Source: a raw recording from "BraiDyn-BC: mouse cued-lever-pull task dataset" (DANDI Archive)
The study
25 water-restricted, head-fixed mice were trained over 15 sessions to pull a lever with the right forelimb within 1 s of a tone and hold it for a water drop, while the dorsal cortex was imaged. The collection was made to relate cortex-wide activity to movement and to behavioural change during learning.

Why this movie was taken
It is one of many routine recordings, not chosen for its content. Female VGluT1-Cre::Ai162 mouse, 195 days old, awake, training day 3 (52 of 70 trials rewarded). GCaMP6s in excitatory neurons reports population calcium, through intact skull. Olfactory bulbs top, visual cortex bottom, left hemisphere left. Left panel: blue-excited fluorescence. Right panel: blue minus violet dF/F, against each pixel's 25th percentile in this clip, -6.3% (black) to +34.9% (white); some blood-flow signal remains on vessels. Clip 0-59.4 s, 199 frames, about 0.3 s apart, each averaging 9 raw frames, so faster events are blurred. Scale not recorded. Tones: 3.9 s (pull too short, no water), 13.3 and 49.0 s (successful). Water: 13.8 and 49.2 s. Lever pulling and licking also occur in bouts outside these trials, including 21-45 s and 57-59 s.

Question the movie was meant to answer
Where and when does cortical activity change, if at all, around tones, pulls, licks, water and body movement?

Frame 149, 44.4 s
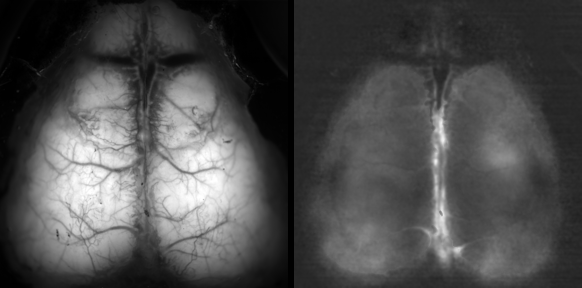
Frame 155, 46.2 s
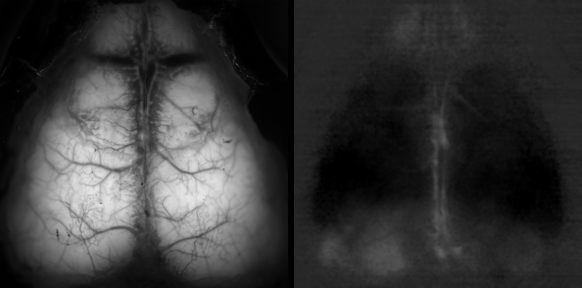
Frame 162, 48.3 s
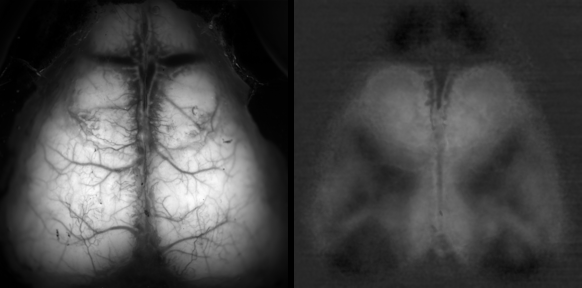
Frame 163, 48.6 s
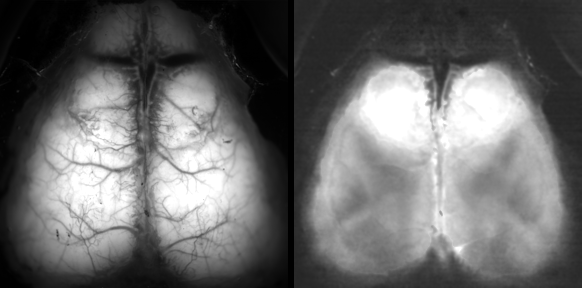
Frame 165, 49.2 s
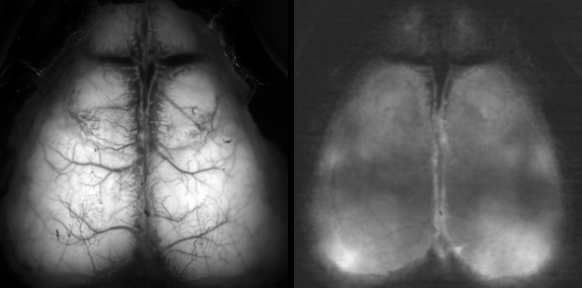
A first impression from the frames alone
A midline frontal-retrosplenial state precedes the burst during stillness. Seen: at 47.4 s medial frontal and retrosplenial populations are active together while somatosensory cortex on both sides is below reference, nearly the inverse of the movement-linked map. At 48.3 s the frontal part has grown and retrosplenial activity persists. The notes record a weaker version at 2.4-2.7 s, also without lick or pull. Known: cingulate and retrosplenial cortex are coupled at rest in rodents. Inference: this is a default-mode-like offline state, and here it passes into the frontal burst, so it may be a permissive state for it.

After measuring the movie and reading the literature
Brain's midline lights up during pauses
In six one-minute clips from four mice, the inner frontal and rear edges of both brain halves sometimes become active together while the body-touch areas stay low, mostly during pauses; a test of whether this sets up the large frontal burst that followed once here did not support it.

The claim that this state permits the frontal burst fails its deciding test. Matched for low limb activity, it preceded 7 of 12 bursts against 4.59 expected (p 0.059); in the other three mice, 2 of 4 against 1.71. An unmatched test had looked strong, 7 against 1.96, but low limb activity alone preceded 10 of 12 and stillness 12 of 12. Nineteen of 26 state runs led to no burst. Pupil, video and full sessions could not be tested.

What is seen is real. Between bouts, this mouse's cortex briefly takes on an hourglass pattern: from about 47.1 s, medial frontal and retrosplenial cortex brighten on both sides of the midline while limb somatosensory cortex lies below reference. At 47.7 s the three read +9.9, +13.5 and -3.9% against noise near 0.2%. There is no lick or pull from 45.1 to 48.7 s. At 48.6 s medial frontal cortex jumps to +33%, with the first lick and before the tone at 49.0 s. Corrections: visual cortex joins in, frame 157 shows only the retrosplenial part, and by 48.3 s limb cortex is no longer low.

Processing did not make the midline rise. The regions avoid the sinus, and the rise is in raw blue with no matching reconstructed violet. It could have shaped the limb dip, which depends on a percentile reference, follows a movement bout and is deepened by the subtraction. 'Silent' overstates it. Averaging to 0.3 s hides finer order.

The pattern recurs in six of six one-minute clips from four mice, including rest without tones or water, though in only 3 and 4 frames in two of them, and the template misses one. Of 55 state frames, 47 fall outside licks and pulls, and load is below average in six of six. But low-limb frames are 81-100% inactive anyway, shift tests reach significance in two of six, midline activity itself rises with movement in six of six, and with limb regressed out it is higher in active frames in four of six. I read this as a recurring medial pattern that stands out when movement stops driving limb cortex, not a demonstrated rest network. Waiting for a tone, gaze or arousal could do the same; the task enforces stillness before tones, and the source paper says retrosplenial and visual traces match pupil dilation.

The nearest paper opened reports a retrosplenial motif before spontaneous movement (PMC12871110). Rat cingulate-retrosplenial coupling and slow pre-pull dynamics are also known. What remains is this specific map in this dataset; its cause is untested.

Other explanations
1. Permissive state for frontal bursts (about 8%).
 Deciding test first: comparing only within low-limb frames, the state preceded 7 of 12 bursts by 0.9-2.4 s against 4.59 expected, p 0.059; without the rest movie 4 of 8 against 3.07, p 0.31; in the other three mice 2 of 4 against 1.71, p 0.69; this clip alone 1 of 1 against 0.78, p 0.78.
 For: an unrestricted shift gave 7 of 12 against 1.96, p < 0.001; burst-within-window frame rates are 18 of 52 state against 19 of 240 low-limb frames without it (frames not independent).
 Against: low limb alone precedes 10 of 12 (5.58 expected, p 0.011) and any stillness precedes 12 of 12; 9 bursts come from this one mouse (8 tested bursts); thresholds were chosen after looking; the medial frontal trace defines both state and burst; 19 of 26 state runs had no burst; maps 0.9 s before the rest bursts are mostly not midline maps.

2. Waiting or preparation for the next tone or self-initiated lick (about 30%, compatible with the best explanation).
 For: pulls reset the 3-4 s interval, so stillness before a tone is built into the task; the index rises before onsets in main, rec_16130855 and rec_16130660; the burst frame contains the first lick (48.7 s) and precedes the 49.0 s tone.
 Against: no comparable rise before onsets at rest or in rec_16130918; none of 8 state frames at rest was followed by an onset within 2 s; in 0 of 6 clips did state frames predict onset beyond shift chance (p 0.23-1.0).

3. Unseen movement, gaze or arousal change (about 25%). RSP and visual cortex rise together here, and the paper says such traces match pupil dilation. Not testable here.

4. Vessel or blood-flow artefact for the midline (about 4%). The sinus does brighten (up to +11 at 47.7 s), but the signal is wider than the vessel, fast and blue-driven.

5. Processing effect on the limb dip (about 50% for the dip, not for the midline rise): percentile reference, post-movement decay and the violet subtraction.

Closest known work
Nearest opened: PMC12871110 (in part), widefield calcium with 17 recurring cortex-wide motifs; parietal-retrosplenial motif 10 is more active 1 s before spontaneous movement. Same: recurring retrosplenial motif, quiet before movement. Differs: no joint medial frontal rise with limb cortex low in the passages read. What is left as new is only that specific map in this dataset; the burst link is not established.

PMC9671502 (opened in part): head-fixed mice self-initiating lever pulls; activity changes for seconds before the pull, and mice move less beforehand. Same: quiet period then action. Differs: limb cortex was the most informative area; no named midline map in the passages read.

PMC10120783 (opened in part): anterior M2 activation and connectivity around spontaneous locomotion. Differs: locomotion; retrosplenial connectivity little changed.

PMC9931216 (opened in part): cingulate, prelimbic and retrosplenial GCaMP co-fluctuate and cycle between states in rats. Differs: fibre photometry, anaesthetised rest, insula as the opponent.

PMC11116703 (opened in part): retrosplenial components dominate under anaesthesia and shrink awake; midline components can be contaminated by blood flow or movement.

PMC9876570 (opened in part): agranular RSP depolarises before awake ripples. Differs: no medial frontal map or limb comparison in the passages read.

PMC5328594 (opened in part): spontaneous awake mesoscale motifs in general.

PMC3220684 (abstract only): default-mode-like connectivity in awake rodents after habituation.

PMC6596733 was tried but is not in the open collection.

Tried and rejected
- Sinus or blood-flow origin: reconstructed violet shows no matching map.
- RSP leading medial frontal, suggested by frame 156: derivative cross-correlation peaks at zero lag in 6 of 6 movies.
- State frames predicting the next lick or pull within 2 s among still frames: 0 of 6 clips beyond shift chance.
- Stronger state before an onset giving a larger frontal rise: r 0.91 in main, influenced by the 48.6 s event, but -0.79, -0.72, -0.47, +0.32 and -0.51 elsewhere.
- Midline activity itself falling with movement: false, it rises in 6 of 6.
- Any midline rise before a burst as predictor: 11 of 12 against 10.42 expected, uninformative.
- State as burst predictor once low limb signal is matched: p 0.059 overall, 0.31 without the rest movie.
- Caveats: ROIs in other mice were placed by eye, cut-offs were chosen after seeing the clip, and pooled shift tests treat bursts as independent.

